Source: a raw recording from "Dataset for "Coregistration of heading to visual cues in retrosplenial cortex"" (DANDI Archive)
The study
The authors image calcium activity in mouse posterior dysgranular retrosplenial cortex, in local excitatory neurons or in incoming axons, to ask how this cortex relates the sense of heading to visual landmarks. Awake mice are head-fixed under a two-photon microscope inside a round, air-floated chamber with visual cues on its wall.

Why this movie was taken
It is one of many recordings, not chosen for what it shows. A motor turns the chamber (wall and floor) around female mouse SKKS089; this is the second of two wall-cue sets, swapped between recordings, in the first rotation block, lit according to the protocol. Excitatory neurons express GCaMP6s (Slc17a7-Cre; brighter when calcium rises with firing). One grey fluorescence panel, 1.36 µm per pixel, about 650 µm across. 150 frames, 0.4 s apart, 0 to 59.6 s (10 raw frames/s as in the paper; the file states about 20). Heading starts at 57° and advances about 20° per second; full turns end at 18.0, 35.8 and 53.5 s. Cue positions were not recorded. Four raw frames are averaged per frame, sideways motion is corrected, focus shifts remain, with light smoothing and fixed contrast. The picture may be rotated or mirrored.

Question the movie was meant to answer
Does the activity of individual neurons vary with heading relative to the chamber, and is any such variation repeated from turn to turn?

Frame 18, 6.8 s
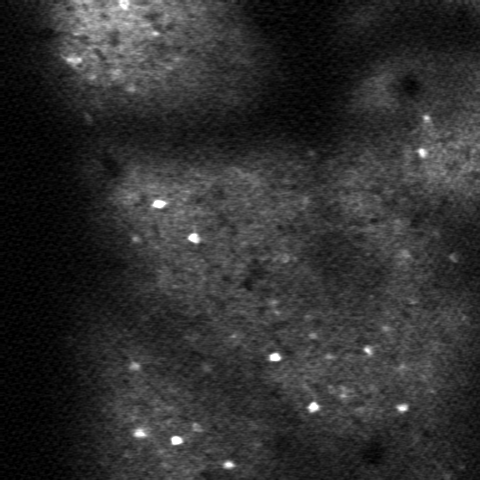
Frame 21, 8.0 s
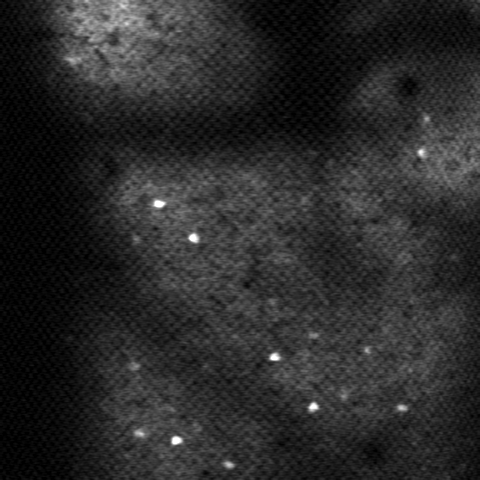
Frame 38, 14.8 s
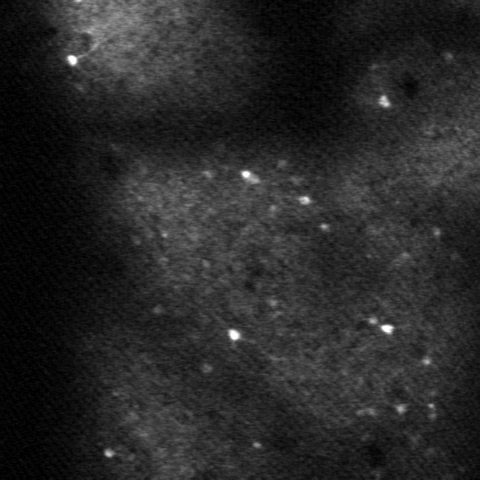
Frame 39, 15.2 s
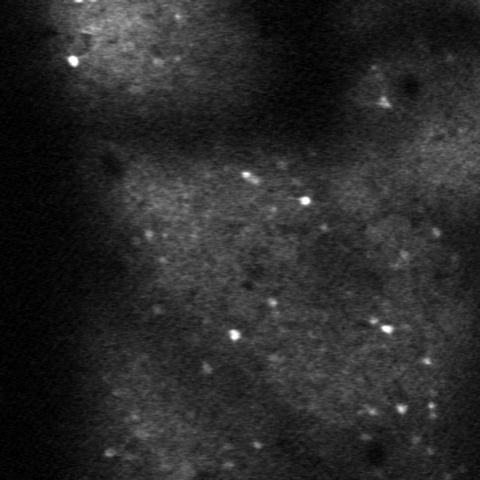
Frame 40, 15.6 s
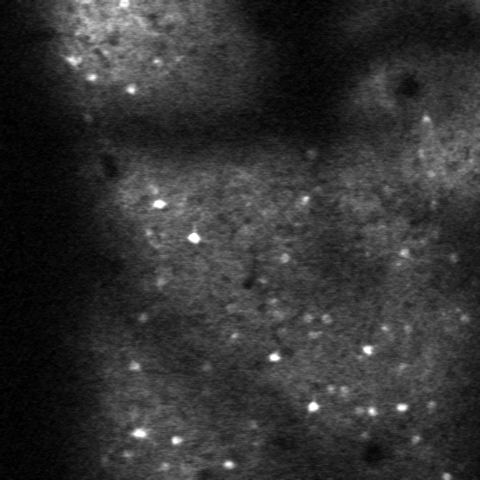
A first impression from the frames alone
One neuron is bright at all five abrupt returns and fades after each, even across the change of ensemble. Seen: this neuron is bright at 6.8, 15.6, 25.2, 32.8 and 51.6 s, the five abrupt returns to the original layer, and fades over the next one to three seconds (8.4, 18.4, 27.2, 37.2, 54.4 s). It belongs to the active set both before and after 32 s, unlike most original-layer neurons. In the sampled outward drifts (4.8, 13.6, 30.4 s) it is faint or absent, although the tissue passes through similar depths in reverse. Established: GCaMP6s decays over about a second or more, which suits the fading. Inference: a cell that only crossed the focal plane should appear on both the outward and return passes, so the asymmetry favours a calcium event tied to the return. The cell may carry a movement, stepping or arousal signal and not a heading signal. Slow settling through an intermediate depth after each return is the main rival explanation.

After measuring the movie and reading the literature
One brain cell fires whenever tissue snaps back
In one recording from one mouse, a nerve cell in retrosplenial cortex lit up each of the five times the brain tissue abruptly slipped back to its usual depth and then dimmed over four to five seconds; this looks more like a burst of activity than a focusing artefact, but focus or heading could still explain it and no body video was available.

What could not be tested comes first: there is no z-stack, red channel or body video, so neither true depth nor movement is known.

What is seen: in one movie the tissue drifts to another depth and snaps back. One neuron is dark in the alternate layer and bright, 0.46-0.69 display units, just after 5 of 5 snaps; no circular shift of its trace does as well (0.53 against at most 0.29). It fades with time constants of 1.0-1.8 s, compatible with GCaMP6s (established knowledge).

Two statements of the reader fail. The cell does appear on the way out, as a brief flash at about a third of the later brightness before 3 of 5 returns, in frames that were not sampled. And it is not alone: 4 of 265 spots respond at all five returns and 11 at three or more, against maxima of 1 and 5 in 200 independent shuffles; shifting all spots together gives larger maxima, 5 and 13.

Focus or calcium? If slow settling dimmed the cell, tissue texture should move the same way each time. It does not: in 2 of 5 cycles it moves towards the intermediate plane while the cell fades, in 2 away from it, and in 1 the answer depends on the region measured. The cell fades alike in all five. That favours calcium, but 2 of 5 cycles fit settling and global texture still predicts the cell well (R2 0.74 against 0.80 for time since return).

Heading is a stronger rival than I first judged. The returns occur near two opposite headings, and two-fold heading predicts the cell with R2 0.76 on the same frames. The evidence against it is one half-turn without a return, at 40-46 s, when the cell stayed silent in similar texture.

Could processing have made it? Averaging four raw frames blends planes for 0.4 s at a snap, which blurs onset but cannot create a fade of seconds. Lateral registration does not correct focus. Display clipping flattens four of five peaks. The excerpt holds only five full returns, so chance coincidence with heading cannot be averaged out.

The five other movies have no such returns. The passages read of the source paper do not report this. Phasic cells after fidgets are the nearest known result; what would be new is only the retrosplenial, turning-floor setting, with movement inferred. The main value is a caution: snaps that recur at fixed headings can mix focus, movement and heading signals.

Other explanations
1. Focus alone: cell steadily bright at an intermediate plane, or overshoot then settling (about 20%). For: flashes in 3 of 5 outward passes; overlap at matched texture; 2 of 5 cycles drift as required; global texture predicts the cell with R2 0.74 (0.78 against 0.78 for time in the first 4 s). Against: 2 of 5 cycles drift the opposite way, so one direction of settling cannot explain all five; texture around the cell predicts poorly (R2 0.32); same-coordinate outward frames range from 0.02 to 0.23.
2. Two-peaked heading or landmark cell (about 22%). For: the five returns fall near two opposite headings (about 193, 11-19, 204, 358, 20 degrees), so heading and return are confounded; two-fold heading R2 0.76. Pre-return flashes at 339, 172, 349 degrees could be the start of the response. The paper describes two-peaked landmark cells with paired cues; this session's cue layout is unknown (keyword 'Stripes'). Against: in the 1 half-turn without a return (40-46 s, 147-269 degrees) the cell stays at 0.00-0.04, in frames whose texture matches f84-89, when it was bright or still fading, (0.47-0.53) as well as bright frames of other cycles do (0.48-0.54). One case only. Single-peaked heading is excluded: peaks fall near both headings.
3. Brightness or neuropil change: unlikely (3%); local ring subtracted, neuropil rises only 0.01-0.07.

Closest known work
Nearest: PMC9512619 (opened). Head-fixed mice, stereotyped fidgets; 13.9% of visual-cortex neurons are 'phasic', rising transiently after fidget onset, stable over trials. Same: repeatable transient after an abrupt event. Differs: visual cortex, video-scored fidgets, no added translational image motion. Left as new: retrosplenial cortex and a turning floor, with movement only inferred.
PMC7438634 (opened): in retrosplenial CaMKII neurons 25.9% correlate positively and 17.1% negatively with run speed in darkness. Same: movement-related cells here. Differs: running, not discrete events.
PMC7318612 (opened): axial motion can mimic movement-related signals; somata are less affected by a few micrometres. Same confound; synapses and a reference volume there.
PMC5557927 (opened): place-like retrosplenial cells on a treadmill; not event-locked.
PMC8823706 (abstract only): angular head velocity cells in mouse retrosplenial cortex, mainly vestibular.

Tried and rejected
Wrong coordinates in the first trace (367,383), owing to the label strip on the sheets. Texture PC1 as sole depth measure: it saturates near the usual plane. Late-frame matches that included frames 1-8 and 147-150, probably themselves just after a return. The R2 comparison of checks (0.77 against 0.33-0.70 for texture and 0.38-0.40 for heading) used different frames and ways of leaving out for heading; replaced by a check, where the advantage nearly vanishes. Claim of flat similarity in cycle 40: withdrawn, it falls slightly. Excursions in other movies: inconsistent. Literature search for postural resets on rotating floors: nothing relevant.

